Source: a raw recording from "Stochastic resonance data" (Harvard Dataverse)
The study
The authors patch-clamp isolated rabbit sinoatrial node cells (perforated patch, current clamp), inject sine-wave or noise currents of different amplitudes, and record voltage and calcium to examine the role of stochastic resonance.

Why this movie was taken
It is one of forty calcium recordings, not chosen for what it shows; some may be repeat trials on one cell. No stimulus for 0-10 s (frames 1-250, its own baseline); white-noise current of listed amplitude 50 pA through the patch pipette for 10-20 s (frames 251-500). No drug is listed. Top: calcium indicator fluorescence (dye not recorded), grey, fixed contrast. Bottom: same field as dF/F, smoothed, black 0 to white 0.67, relative to each pixel's slowly varying 25th percentile; movement or focus shifts also show here. 500 frames, 40 ms each, each averaging 16 camera frames (400 per second, inferred from the voltage trace), binned 2x2, so faster events are blurred. Before-noise and during-noise files were joined at 10 s. The stack may have been filtered in time. Pixel size unknown; voltage not shown. Other cells or debris may be in view; straight horizontal steps or fine grids are probably camera artefacts. Brightness is not comparable between movies.

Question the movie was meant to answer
What does calcium in the cell do, where and when, before and during injected noise current, and does anything differ between the two periods?

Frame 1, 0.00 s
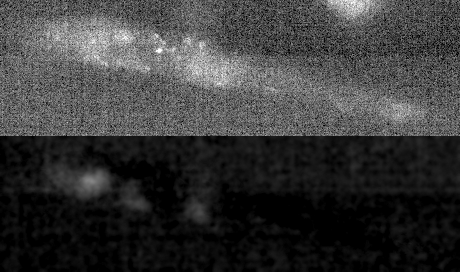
The cell is an isolated rabbit sinoatrial node myocyte, long and thin as pacemaker cells often are, with a broad, brighter half and a slender, dimmer half ending in a small bright swelling. From other work, such cells pace themselves through two coupled systems. Ryanodine receptors on the sarcoplasmic reticulum open in clusters and produce local calcium releases; sodium-calcium exchange extrudes that calcium, carrying inward current that, with funny and calcium currents, drives diastolic depolarisation. At threshold, L-type channels open and trigger release throughout the cell, and SERCA then refills the store. Some isolated cells fail to reach threshold and show only local releases. The experiment asks whether noise current, which perturbs membrane voltage, can help such subthreshold activity reach threshold or otherwise change calcium cycling.

At this moment, before any noise, calcium is raised only locally: dF/F shows one stronger patch in the broad half and two weaker ones toward mid-cell, while the slender half is at baseline. These are probably separate local releases, or the remnants of a small wave, rather than an action-potential transient, which should raise calcium nearly everywhere; one frame cannot tell growth from decay. The steady bright specks mid-cell lack matching dF/F, so they probably reflect dye held in organelles. The rounded body nearby, perhaps another cell, is quiet.

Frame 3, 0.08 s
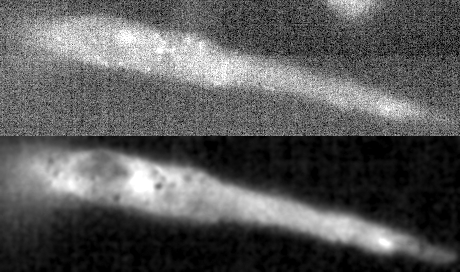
The pacemaker cell has fired on its own: a local release grew and was followed by calcium rising along the whole cell, with no noise current applied. The patch in the broad half strengthened and its peak shifted toward mid-cell by 0.04 s, as in a small wave recruiting neighbouring ryanodine receptor clusters, while the rest of the cell rose only faintly. By 0.08 s even the slender tip was high. Such a near-simultaneous rise is too fast for a diffusing calcium wave, so an action potential opening L-type channels probably triggered it. The local release may have helped depolarise the cell through sodium-calcium exchange, but without voltage that order is only suggestive. The first patches were therefore growing, not remnants.

The rise is strongest just mid-cell of the early release. A second strong spot near the slender end probably owes much to movement: it lies where the terminal swelling now sits, already drawn toward the cell centre by roughly 3% of the visible cell length, so contraction has begun. A dimmer oval in the broad half may be the nucleus, where calcium lags, or partly depleted store. The mid-cell specks change little, supporting trapped dye, and the rounded neighbour stays quiet.

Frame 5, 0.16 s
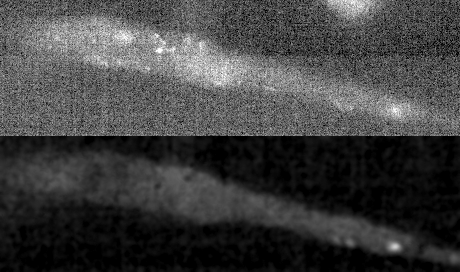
The pacemaker cell is clearing the calcium of its spontaneous beat while its twitch relaxes. dF/F fell along the whole cell between 0.08 and 0.16 s, leaving a low, fairly even residue. SERCA is probably returning most of this calcium to the store, with sodium-calcium exchange extruding the rest, a removal that would also help drive the next diastolic depolarisation.

The terminal swelling, already pulled toward the cell centre at 0.08 s, was still held there at 0.12 s, when the lower margin of the slender half showed sharp dark edges. By 0.16 s the swelling had moved most of the way back and the edges were gone, consistent with relaxation. The small bright spots left at the swelling and nearby margin coincide with structures visible in raw fluorescence, so they may be displacement rather than new local releases.

The broad half's dim oval fell more slowly than the cytoplasm beside it. Its dF/F was about 60% of its neighbour's at 0.08 s but about 90% at 0.16 s. That low peak and slow decline favour the nucleus, which in ventricular myocytes fills and empties later than the cytoplasm because calcium must diffuse through nuclear pores (PMC6373492). Sites that released early and were already recovering would have stayed dimmer.

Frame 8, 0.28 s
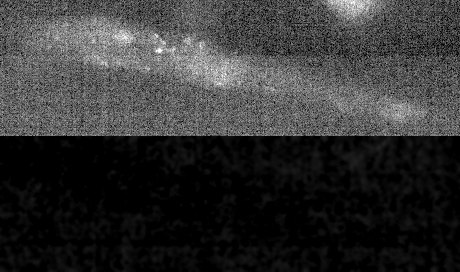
The pacemaker cell has finished clearing its beat and is now in early diastole, with calcium at its lowest so far. The even residue of 0.16 s dropped sharply by 0.20 s, was almost gone by 0.24 s and is absent at 0.28 s. The whole transient, from widespread rise to baseline, therefore took about 0.2 s. Such fast clearance along the cell's full length suggests vigorous SERCA uptake, with sodium-calcium exchange extruding a share. The oval in the broad half held slightly more calcium than the cytoplasm beside it at 0.20 and 0.24 s, as a nucleus emptying late would.

The cell is now as dark in dF/F as the surrounding bath, which means only that calcium has reached its between-beat floor, because each pixel is scaled to its own low level. No local release stands out, as expected if the stores are still refilling and ryanodine receptors are recovering from the beat, though neither is measured here.

The bright spots at the slender end's swelling and margin faded by 0.20 s as the swelling returned to its resting place, which supports displacement during the twitch rather than local releases.

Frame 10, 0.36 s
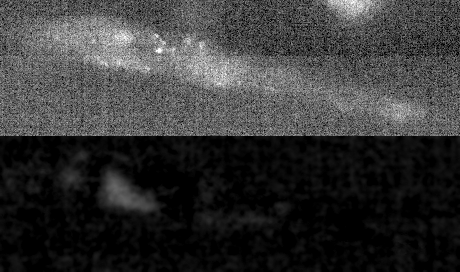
The pacemaker cell's sarcoplasmic reticulum is releasing calcium again, still without injected current. Calcium stayed at its floor through 0.32 s. By 0.36 s a wedge-shaped release spans part of the broad half and extends along its lower margin toward mid-cell, where raw fluorescence also brightens. It is much larger than a single bright point, so it probably involves many ryanodine receptor clusters recruiting one another within about one frame.

A weaker patch nearer the broad end and a faint band from mid-cell into the slender half rise too. These may be separate small releases, or the first sign of a wider rise.

Release resuming within about 0.1 s of clearance implies that store and receptors recover quickly, at least here. The broad half also led before the first beat, so it may be a favoured release region. Sodium-calcium exchange should now be adding inward current, but most of the cell remains near baseline and no whole-cell transient has begun.

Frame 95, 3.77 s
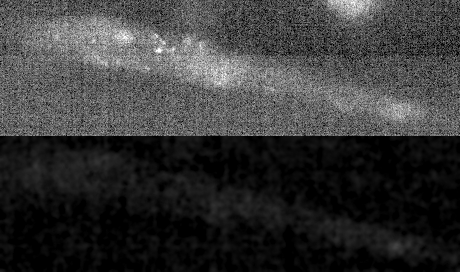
The pacemaker cell is beating spontaneously and regularly, at roughly 2.8 beats per second. Every cycle since 0.36 s has brought a whole-cell transient, with calcium peaks 0.32 to 0.36 s apart, and the cell returns to the same late-decay state at 3.41 and 3.77 s. It is therefore not a dormant cell waiting for noise to bring it to threshold.

In this cycle, calcium stayed near its floor from about 3.45 to 3.53 s. At 3.57 s the clearest local releases were faint patches at mid-cell and in the slender half rather than in the broad half, so the broad half does not always fire first. By 3.61 s the lower part of the broad half nevertheless led a weaker rise already spanning the cell, and the transient peaked near 3.65 s. Local release probably merged with action-potential-triggered release, though voltage is needed to order them. Removal, probably by SERCA and sodium-calcium exchange, left only a faint residue by 3.77 s. Sharp edges at the slender end at 3.69 s again suggest a twitch.

The dim oval again behaves like the nucleus: it was dim at 3.61 s, lagged at the peak, then nearly matched its surroundings by 3.69 s, as expected if calcium diffuses in.

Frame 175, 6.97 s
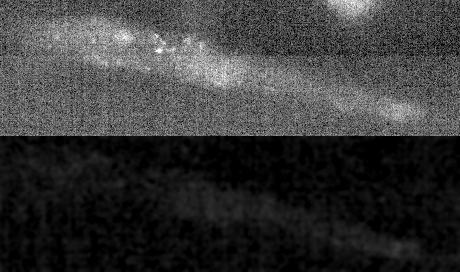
The pacemaker cell is still beating on its own at the same pace: 6.61 and 6.97 s are near-matching late-decay states about 0.36 s apart, as in the earlier cycle. Coupled membrane and calcium cycling is probably stable through this baseline, so any change under noise should be judged against a regular rhythm.

The broad half's lead is clearest in this beat. At 6.81 s calcium there was already high up to a fairly sharp mid-cell boundary, while the slender half had risen only weakly; by 6.85 s the whole cell was high. The broad half then fell first, with mid-cell and the slender half still higher at 6.89 s and holding most of the faint residue at 6.97 s. This probably reflects early store release in the broad half, followed by action-potential-triggered release elsewhere, although stronger local uptake could also hasten its fall.

The oval again lagged at 6.81 and 6.85 s, then nearly matched its surroundings by 6.89 s, further supporting a nucleus.

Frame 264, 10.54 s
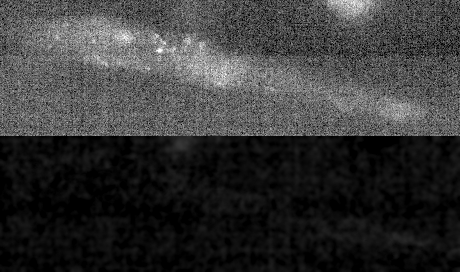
The noise current has been on for about half a second, and the pacemaker cell still beats with the same local-then-global calcium sequence. Beats held their pace up to 10 s, and the first full cycle under noise, from peaks at 10.02 to 10.38 s, also lasts 0.36 s. The release that began the 10.02 s beat was already visible at 9.98 s, so noise did not start it. Noise has caused no obvious change in this cycle, but one cycle cannot reveal greater beat-to-beat variability.

From near floor at 10.26 s, a compact release appeared in the broad half at 10.30 s, with a weaker patch toward mid-cell. By 10.34 s it had expanded across much of that half, while the slender half barely rose. Ryanodine receptor clusters probably recruited one another there. By 10.38 s the whole cell was high, probably after an action potential, and at 10.42 s, as calcium began to fall, sharp edges along the slender half suggest a twitch. Clearance was nearly complete by 10.54 s.

The oval lagged and then evened out by 10.46 s, again fitting a nucleus. The favoured release region thus remains the leader under noise.

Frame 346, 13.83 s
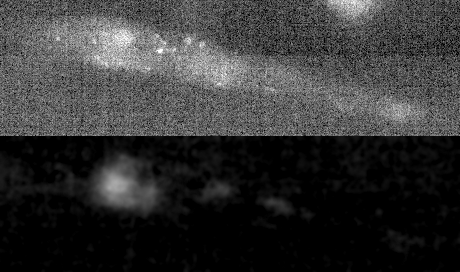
The pacemaker cell is still beating but has slowed, and this is more than one long cycle. Beats held about 0.36 s until about 11.1 s, then spread out. Peaks at 12.27, 12.67, 13.07 and 13.47 s are 0.40 s apart, and 0.36 s after the last of them only a local release is present.

The beat at 11.90 s was the most disordered. Calcium rose over much of the broad half at 11.78 and 11.82 s, while the slender half rose only at 11.86 and 11.90 s, a lead of about 0.09 s against about 0.02 s in baseline. The broad half's own peak was low and broad, probably because its store had partly emptied before the action potential came.

In the present cycle a small focus appeared in the broad half at 13.75 s, about 0.28 s after the peak, at the late end of the baseline range. It grew and advanced toward mid-cell, as expected if neighbouring ryanodine receptor clusters recruit one another; weak patches toward the slender half are probably separate releases. In rabbit pacemaker cells the average time to local release closely predicts cycle length (PMC3695077), so slower release could contribute, as could noise holding voltage from threshold. With 40 ms frames and no voltage, these cannot be separated from each other or from spontaneous drift.

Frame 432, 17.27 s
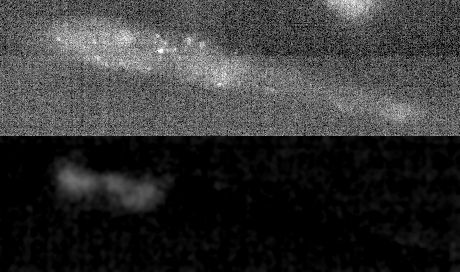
The pacemaker cell is recovering from a slow spell that lasted several seconds. Cycles averaged about 0.41 s from 12.3 to 14.7 s and then about 0.38 s up to 17 s. The latest local-release states, at 16.91 and 17.27 s, are 0.36 s apart, as in baseline. The slowing eased while the noise continued, so it was not a fixed response to the current; adaptation to noise and spontaneous drift would both fit.

The broad half still leads. A compact focus appeared there at 16.79 s, only 0.20 s after the previous peak, but it stayed small for 0.08 s and no whole-cell rise followed until 16.95 s. At 16.91 s two larger releases stand out, near the broad end and closer to mid-cell, with a small one in the slender half; at 17.27 s two foci adjoin or merge. An early release is thus not enough by itself to bring on the beat. Several ryanodine receptor clusters in this half are probably near readiness, with chance openings deciding which fire first.

The ensuing beat is familiar: calcium is up along the cell by 16.95 s, peaks at 16.99 s and clears by 17.15 s, with the broad half falling first and the slender margin showing a twitch at 17.03 s. Several mid-cell specks become dark points at peak, supporting trapped dye.

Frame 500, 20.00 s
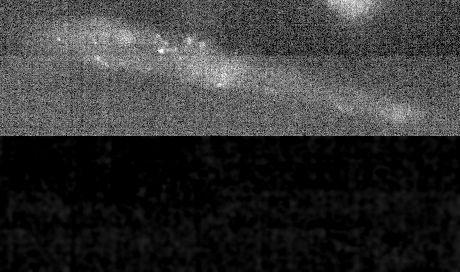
The pacemaker cell ends the noise period back at its baseline pace, averaging about 0.355 s per cycle since 17.35 s, so the slow spell is over although the noise is still on. In the last beat the whole cell fired after only a weak local release. At 19.76 s a small, faint patch of release appeared on the mid-cell side of the broad half; one frame later calcium was high from end to end, with the oval lagging as a nucleus would. In the 6.81 and 10.34 s beats, release had filled much of that half before the slender half rose strongly. Here the action potential probably came before ryanodine receptor clusters could recruit many neighbours. Noise may have nudged the membrane to threshold early, but a few baseline beats, such as that at 2.20 s, also rose at nearly the same time in both halves, so natural variation explains it as well.

The slender end twitched by 19.88 s and calcium was back at its floor by 20.00 s, so clearance is as fast as in baseline. The faint residue at 19.64 s recurs by 19.96 s, making this cycle about 0.32 s, slightly short.

Noise has left the beat's basic pattern unchanged. What differed in this period was a slow spell of several seconds, with one staggered beat near 11.9 s, more than a lasting rise in beat-to-beat scatter.

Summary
This rabbit sinoatrial node cell beat spontaneously throughout. In nearly every cycle, calcium was first released locally in the broad half (0.00, 0.36, 6.77, 10.30, 13.75–13.83, 16.79–16.91 s), probably as ryanodine receptor clusters recruited one another; at 3.57 s it appeared first at mid-cell. Within one to a few frames, calcium rose along the whole cell, too fast for a diffusing wave, so an action potential opening L-type channels probably triggered it. Calcium returned to its floor in about 0.2 s (0.28, 20.00 s), probably through SERCA uptake and sodium-calcium exchange, while the slender end twitched. An oval in the broad half peaked lower and emptied later than the cytoplasm, as a nucleus would. Sodium-calcium exchange may have linked local release to depolarisation, but voltage is not shown.

The cell made 28 beats before noise, about 0.355 s apart. Under noise the pace first held until about 11.1 s, slowed to about 0.41 s between 12.3 and 14.7 s, eased to about 0.38 s until about 17 s, and was back at about 0.355 s by the end.

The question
The movie answers this partly. In both periods, calcium releases locally in the broad half, rises throughout the cell, then clears quickly (baseline: 0.00–0.28, 3.57–3.77, 6.77–6.97 s; noise: 10.30–10.54, 13.47–13.83, 16.91–17.15, 19.76–20.00 s). Noise did not start or stop beating, and clearance looked the same. The difference is the slow spell, which included a staggered beat at 11.90 s in which the broad half led by about 0.09 s instead of about 0.02 s and peaked low; over the whole noise period there were only about one or two fewer beats. The cell already beat regularly, so this recording cannot test rescue of a dormant cell. In another recording with the same listed noise amplitude (598), a regular beater also became slower and less regular a few seconds after noise onset, with small incomplete beats, whereas recordings 607, 609 and 617, which were quiet or nearly quiet just before noise, produced more large transients during it. That makes a noise effect plausible, but one trial without voltage or a matched recording lacking noise cannot separate it from spontaneous drift.

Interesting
First, the broad half usually leads, and in about 40 of 54 beats the first clear release lay at one of three small sites there, although which site fired changed from beat to beat. In rabbit pacemaker cells, ryanodine receptor clusters vary in size, and larger ones are thought to act as hubs that start release (PMC11592670); such hubs, or faster refilling, could explain these sites. I am confident of the lead and fairly confident of the recurring sites, but unsure of the cause. Receptor and SERCA immunostaining in the same cell, plus a store-calcium dye, would test it.

Second, the slow spell began over a second after noise onset and faded while noise continued. Whole-cell transients from 12.3 to 14.7 s were about a tenth larger than in baseline, as expected if longer cycles let the store refill more. The delay suggests altered calcium loading or slow current gating rather than an immediate voltage effect, but drift is equally possible. I am confident of the slowing, not of its cause. Repeated noise and sham trials with simultaneous voltage would test it, with caffeine pulses measuring store load.

Third, local release varied before global beats: extensive at 6.81 and 11.82 s, slight at 19.76 s, and at 16.79 s an early focus preceded the whole-cell rise by about 0.16 s. The membrane may need varying calcium help to reach threshold. The variation occurs in both periods, but 40 ms frames may miss brief releases. Faster imaging with voltage, then ryanodine or exchanger block, would test this.

